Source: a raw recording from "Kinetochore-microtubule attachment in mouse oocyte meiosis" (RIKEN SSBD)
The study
The authors ask how the stability of kinetochore-microtubule attachments is regulated in space and time during meiosis I in mouse oocytes, looking at Aurora B/C kinases and PP2A phosphatase.

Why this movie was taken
It is one of several recordings of oocytes expressing different PP2A regulatory subunits (PR72, B56, B55), each fused to three mEGFPs. This oocyte expresses PR72 ("B2alpha" in the file name). No drug or other treatment is recorded. Left panel: confocal fluorescence, a maximum projection of 17 planes 1.5 µm apart; green is the PR72 fusion, magenta is H2B-mCherry (chromosomes). Right panel: transmitted light, middle plane only. Field 30 µm, 0.068 µm per pixel; 60 frames about 15 min apart, 0 to 887 min. The stage at the first frame is not recorded. Projection hides depth, and events shorter than 15 min can be missed. Images are smoothed, gamma 0.8, with fixed contrast per channel for this movie alone, so weak signal may be mostly background and brightness cannot be compared between movies. Bleaching is uncorrected. Whole-field jumps are probably microscope re-centring. Two frames are missing and black.

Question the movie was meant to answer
Where is the PR72 fusion relative to the chromosomes, and does its distribution change over the recording?

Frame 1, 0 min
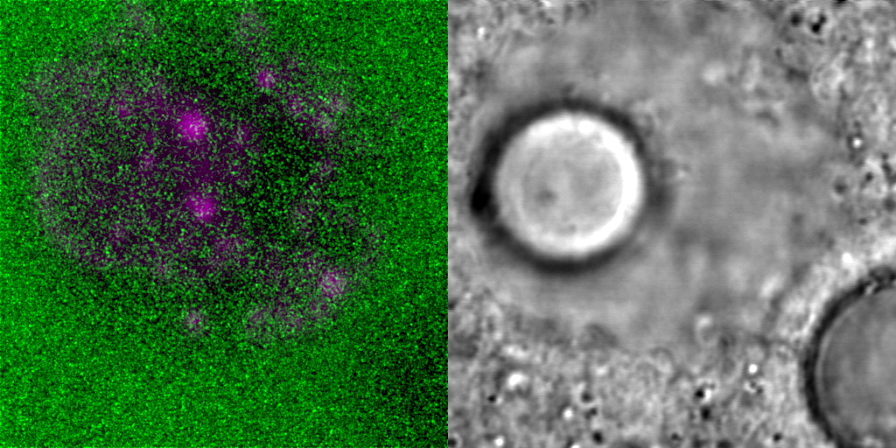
This mouse oocyte is still in prophase I, with an intact nucleus, the germinal vesicle; whether it is held in arrest or already released from it cannot be told from one frame. Transmitted light shows smooth nucleoplasm about 25 µm across, bordered by granular cytoplasm, with a refractile sphere inside that is probably the nucleolus. H2B-mCherry marks diffuse chromatin and several brighter foci, two of them at the edge of this sphere; these are probably clustered heterochromatin. No compact bivalents have formed yet.

In known meiosis I, prophase ends when CDK1 activity rises, the nuclear envelope breaks down, and a spindle without centrosomes captures the bivalents. Aurora B/C phosphorylate kinetochore proteins and loosen microtubule attachments, allowing errors to be corrected; PP2A carrying B56 subunits opposes them and stabilises attachments (PMC7072534). PP2A works as a scaffold, a catalytic subunit and a regulatory B subunit that directs it to its targets, so the location of PR72 could suggest where a PR72-containing phosphatase acts.

The PR72 fusion is now mainly cytoplasmic and depleted from the nuclear region, with no convincing enrichment on chromatin foci. The nuclear envelope probably keeps most of it out, although signal over the nucleus may come from cytoplasm in the projection or from noise. The next test is whether PR72 gathers on chromosomes once that barrier is lost.

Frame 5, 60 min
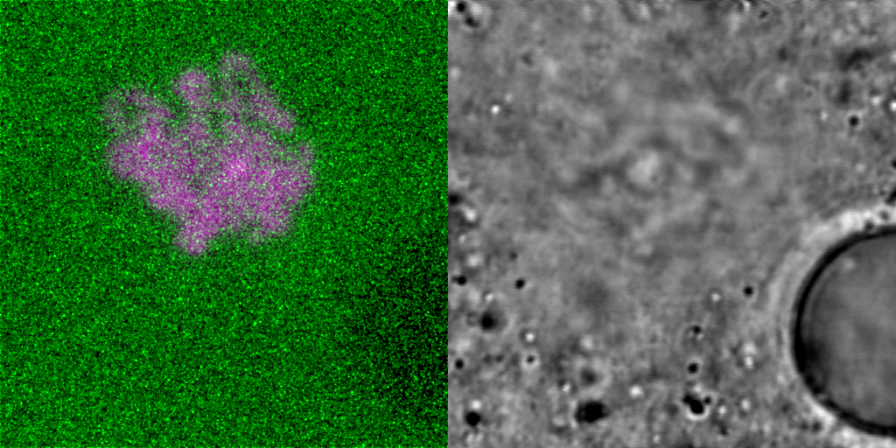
The oocyte is now progressing through meiosis I: its nuclear envelope has broken down, between 45 and 60 min. The germinal vesicle still had a clear rim and a refractile sphere at 45 min; both are now gone and mottled cytoplasm fills the space. The sphere's disappearance supports its being the nucleolus, which disassembles as CDK1 activity rises in other oocytes.

H2B-mCherry now marks condensed, lobed chromatin gathered into a cluster about 14 µm across, where it had spanned roughly the whole nucleus. Compaction and probably early microtubule or actin forces draw the bivalents together, although neither filament is labelled.

PR72 has filled the former nuclear space, supporting the envelope as the barrier. It now looks nearly uniform, with no enrichment on chromosomes, where it is if anything about 5% lower than beside them: access alone has not concentrated it there, although weak kinetochore binding could be hidden by noise and projected cytoplasm.

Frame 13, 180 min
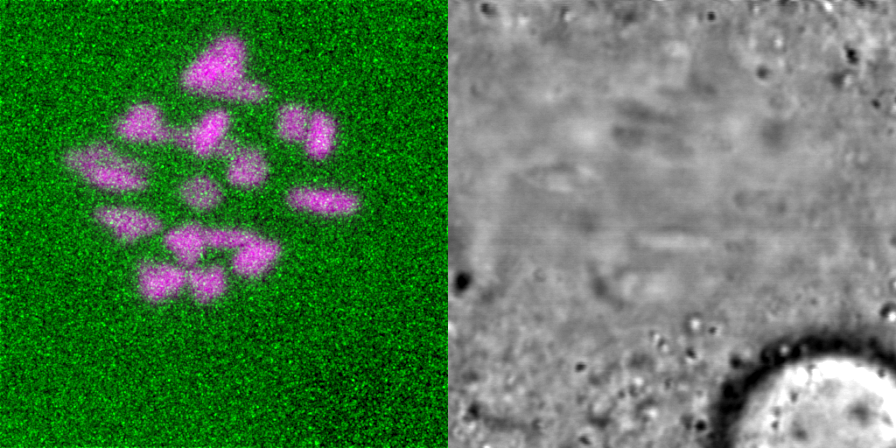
The oocyte has entered prometaphase I: its clustered chromatin has resolved into individual bivalents, and spindle forces are now probably stretching them. H2B-mCherry still marks a crowded mass at 75 min, mostly separate compact bodies by 105-120 min, and a scattered group about 20 µm across by 135 min. The growing microtubule mass probably pushes and transports the bivalents outward.

By 165-180 min several bivalents are elongated to 4-5 µm, roughly parallel to one another. This suggests tension along a shared spindle axis. The parallel streaks in transmitted light are mostly these same bivalents, so they confirm the stretching but are not separate evidence of spindle fibres; the largely granule-free zone around them does fit a growing spindle that excludes organelles. The bivalents have not gathered into a metaphase plate, and stretching alone does not prove correct attachment; in other mouse oocytes, Aurora B/C-dependent correction continues at this stage.

PR72 remains diffuse, without convincing enrichment on bivalents or in the presumed spindle. Its dim patch beside the chromosomes overlies a refractile droplet, probably injection oil, so it reflects excluded cytoplasm.

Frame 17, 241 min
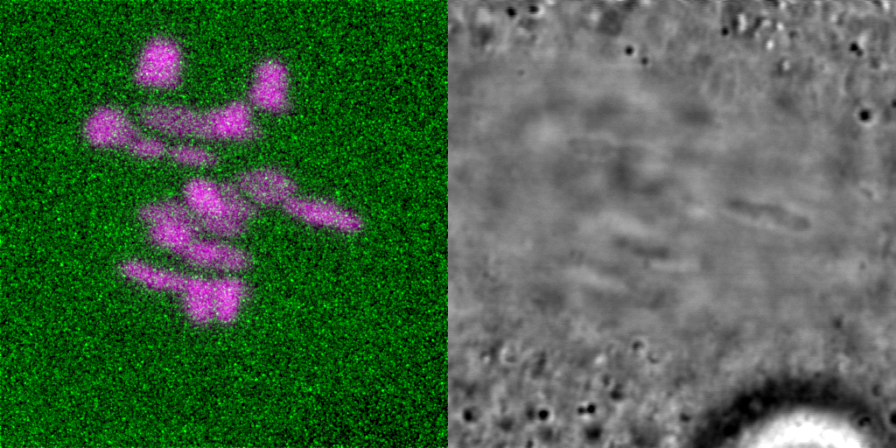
The bivalents are congressing, though not yet aligned: the oocyte remains in prometaphase I. H2B-mCherry shows them scattered around a sparsely filled centre at 195 min, perhaps resembling the prometaphase belt described in other mouse oocytes. By 226-241 min most have moved into a ragged band crossing the presumed spindle axis, with the half nearest the oil droplet narrowing most. Microtubule motors and increasingly end-on kinetochore attachments probably drive this.

More bivalents now lie stretched along the axis. One remains outside the band throughout, about 5 µm long and visible in transmitted light as a thin rod in the granule-free zone. Its tension suggests opposing attachments, but it has not reached the equator. Others stay compact, perhaps under less tension or seen end-on.

PR72 remains diffuse, with no enrichment on stretched or compact bivalents, so congression brings no detectable recruitment. Its dim patch weakens as the droplet shifts away, supporting exclusion.

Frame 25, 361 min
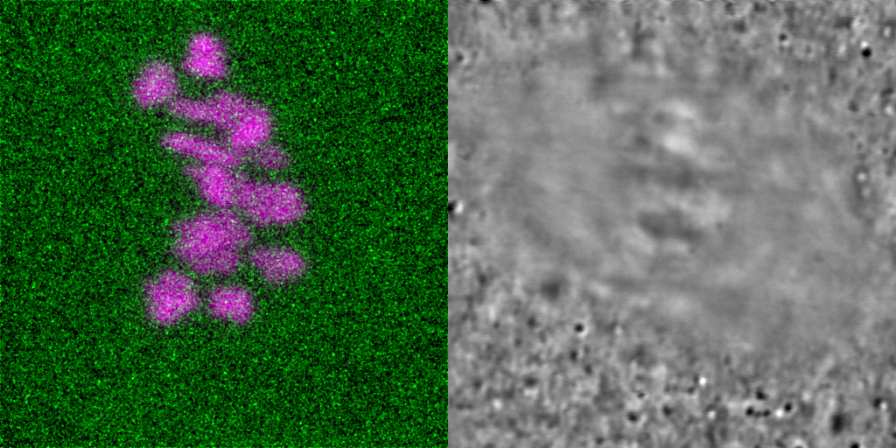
The bivalents have largely aligned into a loose metaphase-like band, and the oocyte is now probably in late prometaphase or early metaphase I. Most of the gathering happens by 286 min: H2B-mCherry narrows along the spindle axis from about 19 to 11 µm, and the former outlier appears to have joined the group. Alignment then fluctuates rather than steadily tightening. One body lies off the band at 316 min, the group is compact at 346 min, and it loosens slightly by 361 min. Microtubule motors and changing attachments probably keep shifting bivalents about the equator, possibly with continued error correction.

The band now lies between two granule-free half-zones, consistent with a bipolar spindle. Many bivalents look rounder, through lower tension or a changed viewing angle; none has visibly separated into two sets, so anaphase has not begun.

PR72 stays diffuse, so alignment brings no detectable recruitment. Its dim patch disappears as the oil droplet leaves, further supporting exclusion.

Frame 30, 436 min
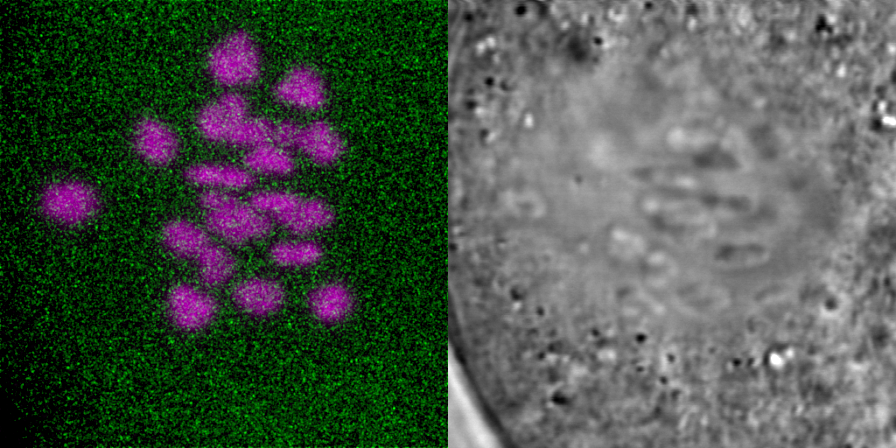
The oocyte is still in prometaphase/early metaphase I, and its spindle is probably tilting as it nears the cortex. At 421 min H2B-mCherry resolves about 20 bodies in an open rosette, matching the mouse's 20 bivalents. This suggests a view nearly along the spindle axis, not homologue separation. By 436 min several bivalents are elongated and parallel again, so the axis has probably swung back toward the image plane. Some earlier fluctuations in band width may therefore have been tilt too.

The cell edge enters view from 391 min and now lies close to the chromosomes. This fits the actin-dependent spindle migration known in mouse oocytes, though actin is unlabelled.

One compact bivalent now lies about 12 µm from the band's centre, on the cortical side. It may have lost or changed attachment, or been hidden by the end-on projection; either way, alignment is incomplete and anaphase has not begun.

PR72 remains diffuse, without convincing enrichment on aligned bivalents or the outlier; its dark margin is outside the oocyte.

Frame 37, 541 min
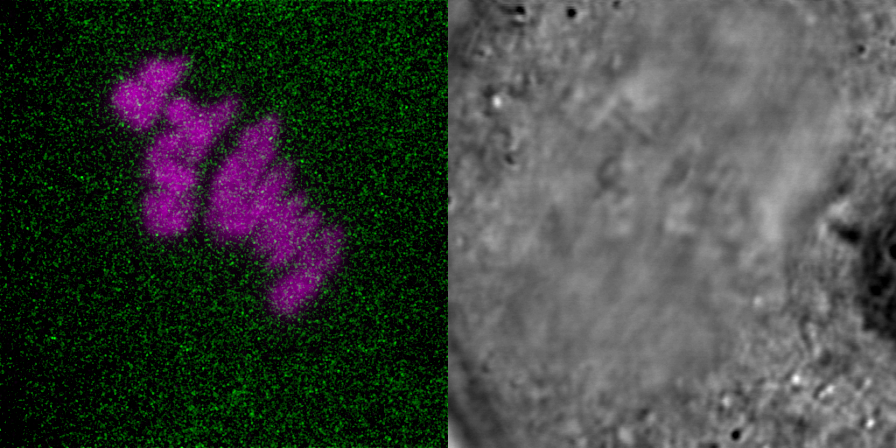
The oocyte is still in prometaphase/early metaphase I, with its bivalents under renewed tension and its spindle turning. By 451 min H2B-mCherry marks parallel, stretched bivalents viewed side-on, supporting the tilt interpretation. Their shared axis then swings by roughly 40° between 451 and 511 min, mostly after 466 min, and diagonal streaks in the granule-free spindle zone later match it. The cell edge stays on broadly the same side, so the spindle probably pivots within the oocyte, although rotation of the whole cell may contribute.

The outlier moves from about 12 to 7 µm from the band's centre by 481 min, consistent with congression, but cannot be followed reliably after 511 min. By 541 min the chromatin forms two unequal clumps, separated mainly along the plate rather than toward opposite poles. This suggests uneven alignment or projection, not anaphase.

PR72 shows no convincing enrichment on stretched, aligned or lagging bivalents. It is now slightly lower over the spindle zone than in the granular cytoplasm around it, as if the spindle leaves less room for it, although a fall in signal toward the cell edge accounts for part of this. Its overall signal dims, as it also does in PR72 oocytes recorded in parallel, so bleaching or shared imaging conditions probably contribute; weak binding would be even harder to detect.

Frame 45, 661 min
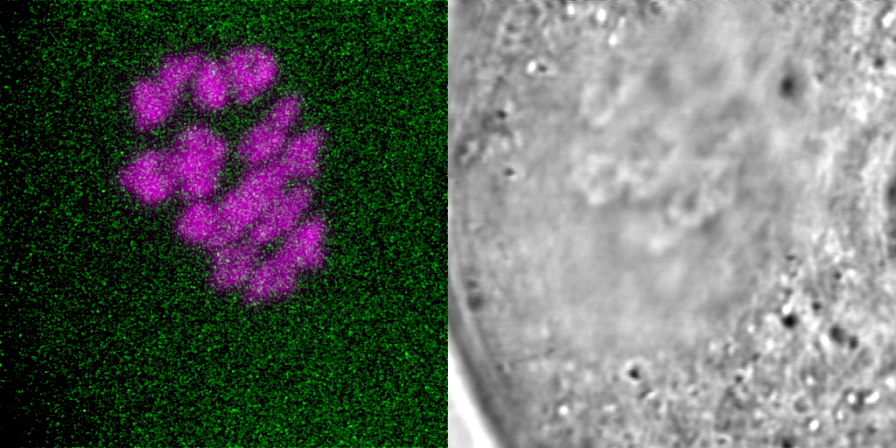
The oocyte has still not entered anaphase I, about 10 h after envelope breakdown, and its bivalents remain paired on a spindle that is probably tilting again. H2B-mCherry marks a side-on band through 616 min, then about 15 resolvable bodies in a broader, partly open array by 646-661 min. Overlap probably hides the rest of the 20 bivalents. The two clumps seen at 541 min have not moved toward opposite poles, supporting uneven alignment or projection.

The bivalents away from the cortex stay elongated and parallel, suggesting tension, while those nearer it look rounder. A compact body protrudes on the cortical side at 586 min but is less isolated by 601 min, so chromosomes may still be shifting about the equator. Tilt alone could account for much of this; incomplete attachment could keep the spindle checkpoint active, but neither is directly reported here.

PR72 remains diffuse, with no convincing enrichment on stretched or rounded bivalents, so prolonged alignment brings no detectable recruitment.

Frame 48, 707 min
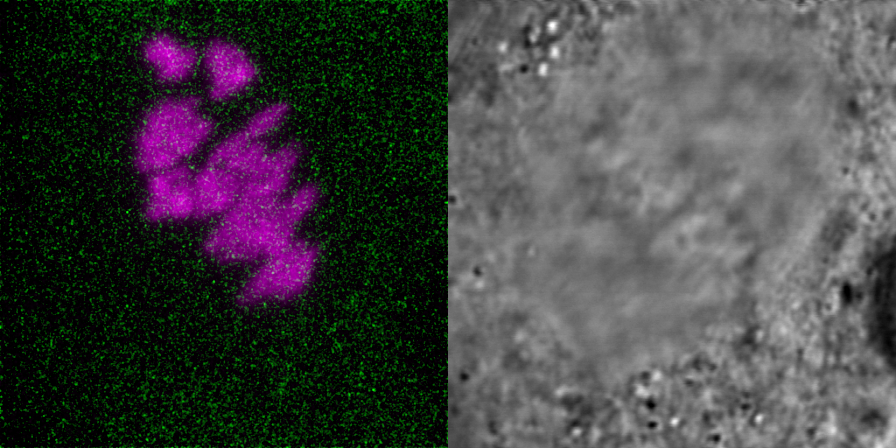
The oocyte remains in metaphase-like meiosis I. Its spindle has probably swung back toward the image plane, and the bivalents are again under tension. H2B-mCherry shows the partly open array closing gradually into a side-on band, from about 14 µm wide along the spindle axis at 661 min to 12 µm at 707 min. Its middle bivalents lie stretched and parallel within the granule-free spindle zone. This supports the earlier tilt reading.

Two compact bodies lie apart from the band at one end by 692 min and stay there at 707 min. They are displaced along the plate, not toward opposite poles, so these are more likely two peripheral bivalents than separating homologues, though a split pair cannot be excluded. No two chromatin sets have formed, so anaphase I has not begun.

The cell edge leaves view as the droplet returns opposite, so spindle-cortex distance cannot be judged.

PR72 is dimmer and shows no convincing enrichment on stretched or peripheral chromosomes; it is slightly lower over the chromosomes and spindle zone than in the neighbouring granular cytoplasm. Dimming in parallel PR72 oocytes points partly to bleaching or shared imaging conditions, though protein loss or a depth change could add to it.

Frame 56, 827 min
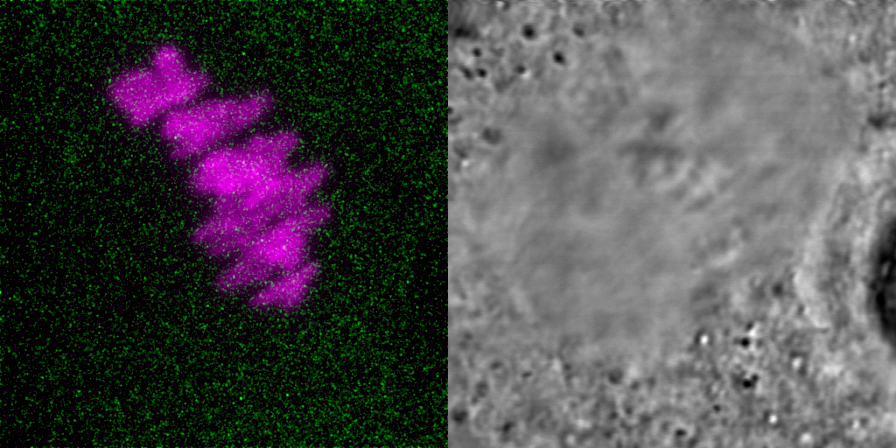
The oocyte is holding a metaphase I-like spindle with its bivalents under sustained tension, about 13 h after envelope breakdown. H2B-mCherry marks parallel, stretched bivalents lying side-on throughout. The band narrows along the spindle axis from about 10 to 8 µm by 812 min, then widens back to about 10 µm at 827 min, so alignment still fluctuates rather than steadily improving; small changes in viewing angle may contribute.

The two compact peripheral bodies rejoin the end of the plate by 722 min. This makes lasting homologue separation less likely, although that end still looks clumped and partly set apart at 827 min. No chromosome set has moved poleward, so anaphase I has not begun. In many mouse oocytes it would have by now; persistent checkpoint signalling, incomplete APC/C activation or imaging stress could explain the delay, and an effect of PR72 expression cannot be tested without a control.

PR72 remains weak, with no enrichment on chromosomes even as tension persists; it is about 10% lower there than just beside them.

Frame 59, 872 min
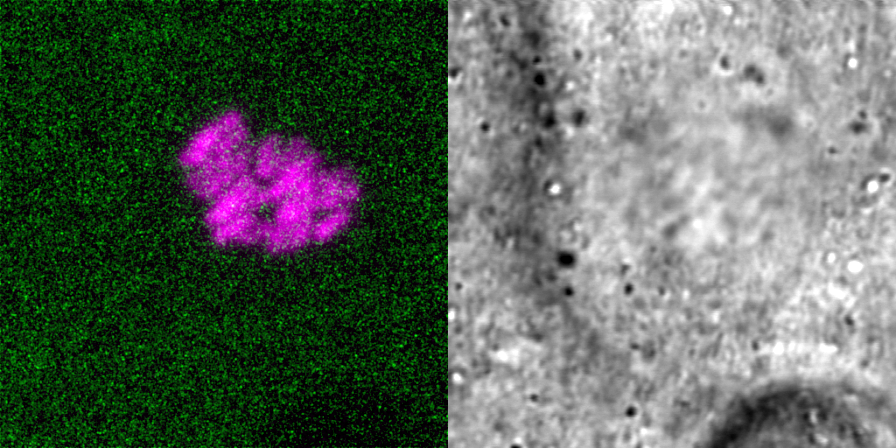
The oocyte has probably entered anaphase I between 842 and 872 min, about 13 h after envelope breakdown. At 842 min H2B-mCherry still marks stretched bivalents in a band about 11 µm wide; by 857 min the chromatin spreads to about 15 µm along the spindle axis, with some small bodies at one end of the plate clearly apart. This may be homologues starting to separate, probably as APC/C activation frees separase to cleave arm cohesin. But many bodies are still elongated and no gap divides two sets, so a tilted, loosened plate like that at 661 min remains possible in this frame.

By 872 min only one compact cluster, about 12 by 9 µm, remains. It could be one segregated set seen roughly from the pole, with its partner outside the re-centred field or depth, or both sets overlapping in projection. Tilt alone is unlikely, because an end-on plate should look broad, as at 421 min. Granular cytoplasm replaces much of the clear spindle zone, but neither a second set nor a polar body is identifiable, so completed division is unproven.

PR72's apparent brightening at 857 min is probably an illumination change, because transmitted light jumps with it and parallel oocytes brighten at the same time. At 872 min it stays bright here, probably because the field has moved to another place or depth. It shows no enrichment on chromosomes.

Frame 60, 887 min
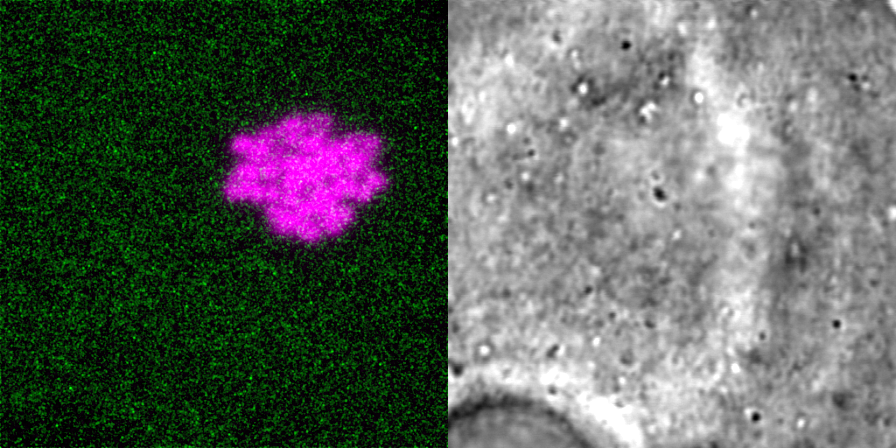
The oocyte's chromosomes have packed into a denser, rounder rosette, consistent with early post-anaphase clustering but not proof that meiosis I is complete. H2B-mCherry marks a lobed mass about 11 by 9 µm, with fewer gaps than at 872 min and no individual bivalents resolvable. This is probably a view down the spindle axis, with compaction raising the signal; a second set hidden in depth would add little brightness to a maximum projection. Both sets may still overlap here. No separate partner set or polar body is identifiable, and the pale band in transmitted light cannot be assigned to a furrow.

PR72 shows no convincing enrichment on the cluster, where it is slightly lower than in the cytoplasm around it. Its one clear redistribution was entry into the nuclear space at envelope breakdown; it later became slightly lower over the chromosomes and spindle zone. Chromosome or kinetochore recruitment was never detected, though weak or brief binding could be lost in the noise.

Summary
Meiosis I requires bivalents to attach to a bipolar spindle. In known biology, Aurora B/C loosens faulty attachments and PP2A carrying B56 subunits stabilises them (PMC7072534). At 0 min this oocyte had an intact germinal vesicle, with PR72 mainly cytoplasmic. The envelope broke down between 45 and 60 min, the nucleolus-like sphere disappeared, chromatin condensed, and PR72 entered the nuclear space. Individual bivalents resolved by 105-135 min and many were stretched by 165-180 min, probably by spindle forces. They congressed into a ragged band by 241 min and a loose plate by 286-361 min. For hours afterwards, alignment fluctuated while the presumed spindle changed orientation, which makes some apparent changes in the plate ambiguous. Stretched bivalents persisted until 842 min, consistent with sustained tension. Chromatin spread along the spindle axis at 857 min, through early anaphase or tilt, then appeared as one compact cluster at 872-887 min, so anaphase I probably began between 842 and 872 min. Two separate chromosome sets and a polar body were never identified, so segregation remains unproven.

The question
The movie answers this largely. PR72 is mostly outside the nucleus at 0 min and diffuse around the chromosomes from 60 min, so its one clear redistribution is entry at envelope breakdown. It is never enriched on scattered, stretched or aligned bivalents or on the final cluster: its signal there is about 5% below the immediate surroundings early and about 10% below later. A weaker change follows. The spindle zone matches the granular cytoplasm until about 270 min and is lower from about 436 min, by roughly 5-10% after allowing for the fall in signal toward the cell edge. Two PR72 oocytes recorded in parallel show a darker spindle zone more clearly. The comparison that helps most is a B56 oocyte, where spots at the ends of bivalents are obvious before anaphase; recruitment that strong would have been seen here. Weaker or brief kinetochore binding could still be lost in noise, projected cytoplasm or the 15 min intervals, and kinetochores and microtubules are unlabelled. PR72's signal weakens overall in this oocyte and in parallel ones, partly through bleaching or shared imaging conditions, and its jump at 857 min is probably illumination.

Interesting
1. PR72 was depleted from the germinal vesicle, which may restrict this phosphatase's access to chromatin before breakdown. Depletion is fairly certain; its mechanism is unknown. Single optical sections, an mEGFP-only control and blocking nuclear export would separate size exclusion from active export.

2. One bivalent lay stretched outside the band around 195-241 min. It may have been under tension from both poles before reaching the equator. Stretching is clear; its attachment state is a guess. Labelled kinetochores and microtubules, tracked in 3D every 1-2 min, with Aurora B/C inhibition in parallel, would test this.

3. Probable anaphase came about 13 h after envelope breakdown. Of three other PR72 oocytes recorded in parallel, one showed two chromosome sets by about 541 min and two had not visibly divided by 887 min, so late or absent anaphase was not peculiar to this cell. Incomplete attachment, a persistent checkpoint, PR72 expression or imaging stress could explain it. Uninjected and mEGFP-only controls, a low-light series, MAD2 and securin reporters and checkpoint inhibition would help distinguish these.

